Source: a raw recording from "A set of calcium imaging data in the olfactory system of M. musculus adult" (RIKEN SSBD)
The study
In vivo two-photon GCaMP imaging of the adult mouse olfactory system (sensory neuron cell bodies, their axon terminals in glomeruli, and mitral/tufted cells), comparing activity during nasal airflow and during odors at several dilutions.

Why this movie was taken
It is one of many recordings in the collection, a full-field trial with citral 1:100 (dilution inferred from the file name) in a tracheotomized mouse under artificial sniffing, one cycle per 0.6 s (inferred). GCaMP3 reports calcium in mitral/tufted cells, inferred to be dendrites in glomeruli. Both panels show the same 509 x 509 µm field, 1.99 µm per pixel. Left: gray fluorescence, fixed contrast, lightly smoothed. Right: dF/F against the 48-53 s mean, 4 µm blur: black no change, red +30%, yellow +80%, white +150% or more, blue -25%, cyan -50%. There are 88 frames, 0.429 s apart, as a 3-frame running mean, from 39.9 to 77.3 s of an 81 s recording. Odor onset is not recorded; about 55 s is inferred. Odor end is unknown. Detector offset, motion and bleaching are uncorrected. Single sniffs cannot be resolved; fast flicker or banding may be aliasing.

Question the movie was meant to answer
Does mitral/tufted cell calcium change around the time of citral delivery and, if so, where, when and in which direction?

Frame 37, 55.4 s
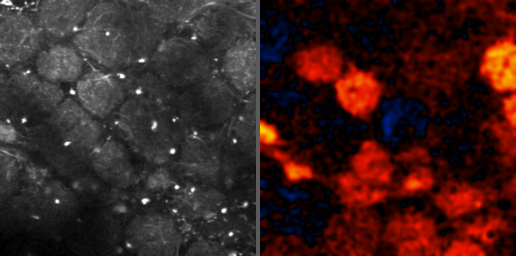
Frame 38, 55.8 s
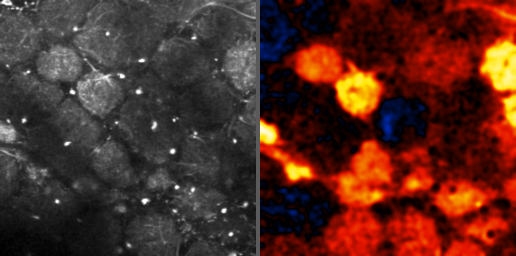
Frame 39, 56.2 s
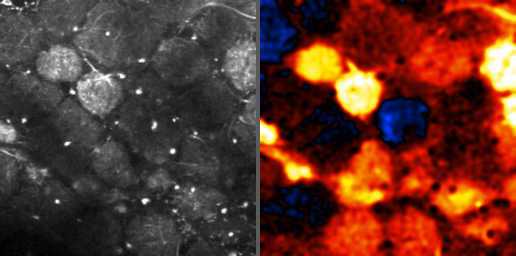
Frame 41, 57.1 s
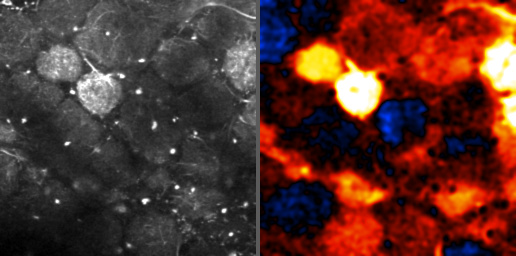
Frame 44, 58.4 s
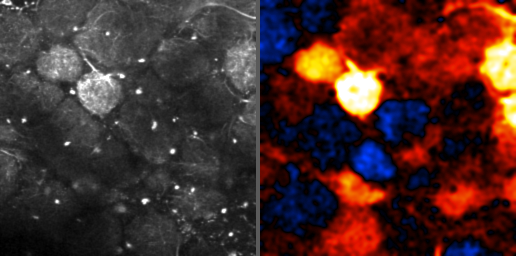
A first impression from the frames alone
Brief citral excitation turns into deep suppression that outlasts the odor. Seen: tufts in these three places rise in the first 1-2 s, collapse while other glomeruli are still strongly excited, cross below reference by about 58.4 s and stay low to 77.3 s, about 10 s past the probable odor end. The notes report the same sequence in a second citral trial. Established: indicator decay can return a signal to reference but cannot take it below reference. Inference: the most sensitive sensory neurons may be driven into depolarisation block or deep adaptation at this fairly high concentration and lose their sniff-driven output too. Long presynaptic or local inhibition is the main alternative. If block is correct, a suppressed glomerulus could mark a very sensitive receptor rather than an unresponsive one.

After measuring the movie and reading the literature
Citral briefly excites, then silences, a few glomeruli
In a mouse's smell centre, three small zones light up for about two seconds when citral arrives (two of them clearly in both trials), then fall below resting level and are still low about nine seconds after the smell has apparently ended; the cause was not tested.

The proposed cause, block of sensory neurons, could not be tested: no sensory-terminal, dilution or blank recording is available, and the movie ends before recovery. What follows separates what is seen from that inference.

Seen. Tufts are the dendrites through which mitral and tufted cells receive one receptor type's input. After citral arrives, three zones rise for one to two seconds, cross zero by frames 40-44, and end at -0.12 to -0.19 dF/F. Lasting suppression appears in 3 of 3 zones in both trials. The preceding burst stands clear of its surround in both trials in 2 of 3 zones. For the lower right zone, cut by the frame edge, it does so in one trial only, so scattered light may contribute.

Other glomeruli switch off at about 67.5 s, the inferred odor end. Two zones show no step and almost no recovery over the next nine seconds; the third slowly begins to return. A top-left glomerulus suppressed without prior excitation recovers within about a second. That contrast rests on three zones against one glomerulus seen in both trials; it does not establish a rule.

Could processing have made this? The panels are a 3-frame running mean, blurred and uncorrected for detector offset. Averaging can soften timing by about a second and blur can mix neighbours, chiefly affecting B's burst. Neither creates 20 s of zone-shaped suppression, which survives ring subtraction in the gray panel, with sub-pixel drift and agreement between trials. Offset makes the depth uncertain.

Inferred. Lateral inhibition should usually end with the excitation driving it, so I put loss of sensory-neuron output at about 50% and long intraglomerular or presynaptic inhibition at 30%. Several measurements do not help block. Depth does not follow burst size; two equally truncated glomeruli barely undershoot. Onset shows no consistent lead, so high receptor sensitivity is unsupported. Ongoing fluctuations fall by 30-62% in A and B, but an unsuppressed zone quietens as much, and C does not quieten during odor in the main movie.

Known. PMC11633753 describes the same course for strong ethyl tiglate, including in sensory terminals and under GABAB/D2 blockade, and models it as depolarisation block. Its test of 10% citral for 3 s found no such glomerulus on the dorsal bulb. The source paper could not be found or read. What remains new is modest: another odor, two to three zones in one field, and the contrast with suppression that ends with odor. All of it comes from two trials of one field. Sensory-terminal imaging across citral dilutions, for at least a minute after odor, would decide.

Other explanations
1) Long intraglomerular inhibition of tufts or presynaptic GABAB/D2 inhibition started by the zone's own burst: 30%. Fits burst-then-suppression in A and C. Against: must last 20 s and ignore odor end; blocking these receptors did not abolish the closest published case. Not tested here.
2) Lateral inhibition from other glomeruli: 8%, somewhat likelier for B, whose own burst is doubtful. Against: no relaxation when the excited glomeruli switch off, whereas the top-left glomerulus recovers within about 1 s. The center glomerulus stays active after odor, so a lasting lateral source is not fully excluded.
3) Intrinsic after-hyperpolarisation or lost self-sustaining tufted activity: 9%. Against: larger, longer bursts elsewhere leave no undershoot.
4) Artefact of focus, motion, bleaching, blood flow or processing: 3%. Against: zone-shaped, ring-subtracted, both panels, both trials, sub-pixel drift.

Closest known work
Nearest, opened: PMC11633753. Same: the tufts of the most sensitive glomerulus answer strong odor with a brief burst, fall below baseline, and rebound long after odor (captions of Fig. 2H, 2K suggest this); also in sensory terminals, survives GABAB/D2 blockade, modelled as depolarisation block. Differs: ethyl tiglate and hexyl acetate; 10% citral for 3 s gave no adaptation index above 1 in four mice. Left as new: citral, up to three zones in one field, and a side-by-side contrast with a glomerulus whose suppression ends with odor.
PMC8059884 (opened): glutamate input and tuft calcium suppressed together; biphasic glutamate in 3.5% of glomerulus-odor pairs. Passages read do not describe suppression 10 s after odor.
PMC11908152 (opened): sensitive tuft glomeruli are non-monotonic with concentration, attributed to inhibition and not to rapid adaptation.
PMC4585128 (opened): 30 s odor reduces later tuft responses for minutes, peripheral origin; tests evoked responses, not a fall below baseline.
PMC7335155 (opened): receptor antagonism between odors; different phenomenon.
PMC6045664 (opened): no passage on block found.
PMC6666444 (Lecoq 2009): tried, not in the open collection; a lead only.

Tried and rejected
Tile counts as strong statistics: they come from 3 zones against 1-2, so only the zone count is kept; exceptions appear at low thresholds. B as a clean burst: rejected for the second trial. Fluctuation loss as a mark of block: not specific, since (5,132) also quietens and C shows none during odor in the main movie. Loss of the aliased 0.66 Hz sniff rhythm: present in A but weak before odor and near the floor in B and C. Onset latency: no consistent lead. Depth graded with burst: not seen. Recovery time: A and B still flat at the end. Recovery between trials: A's pre-odor gray level is similar (0.127, 0.121), but trial order and interval are unknown.

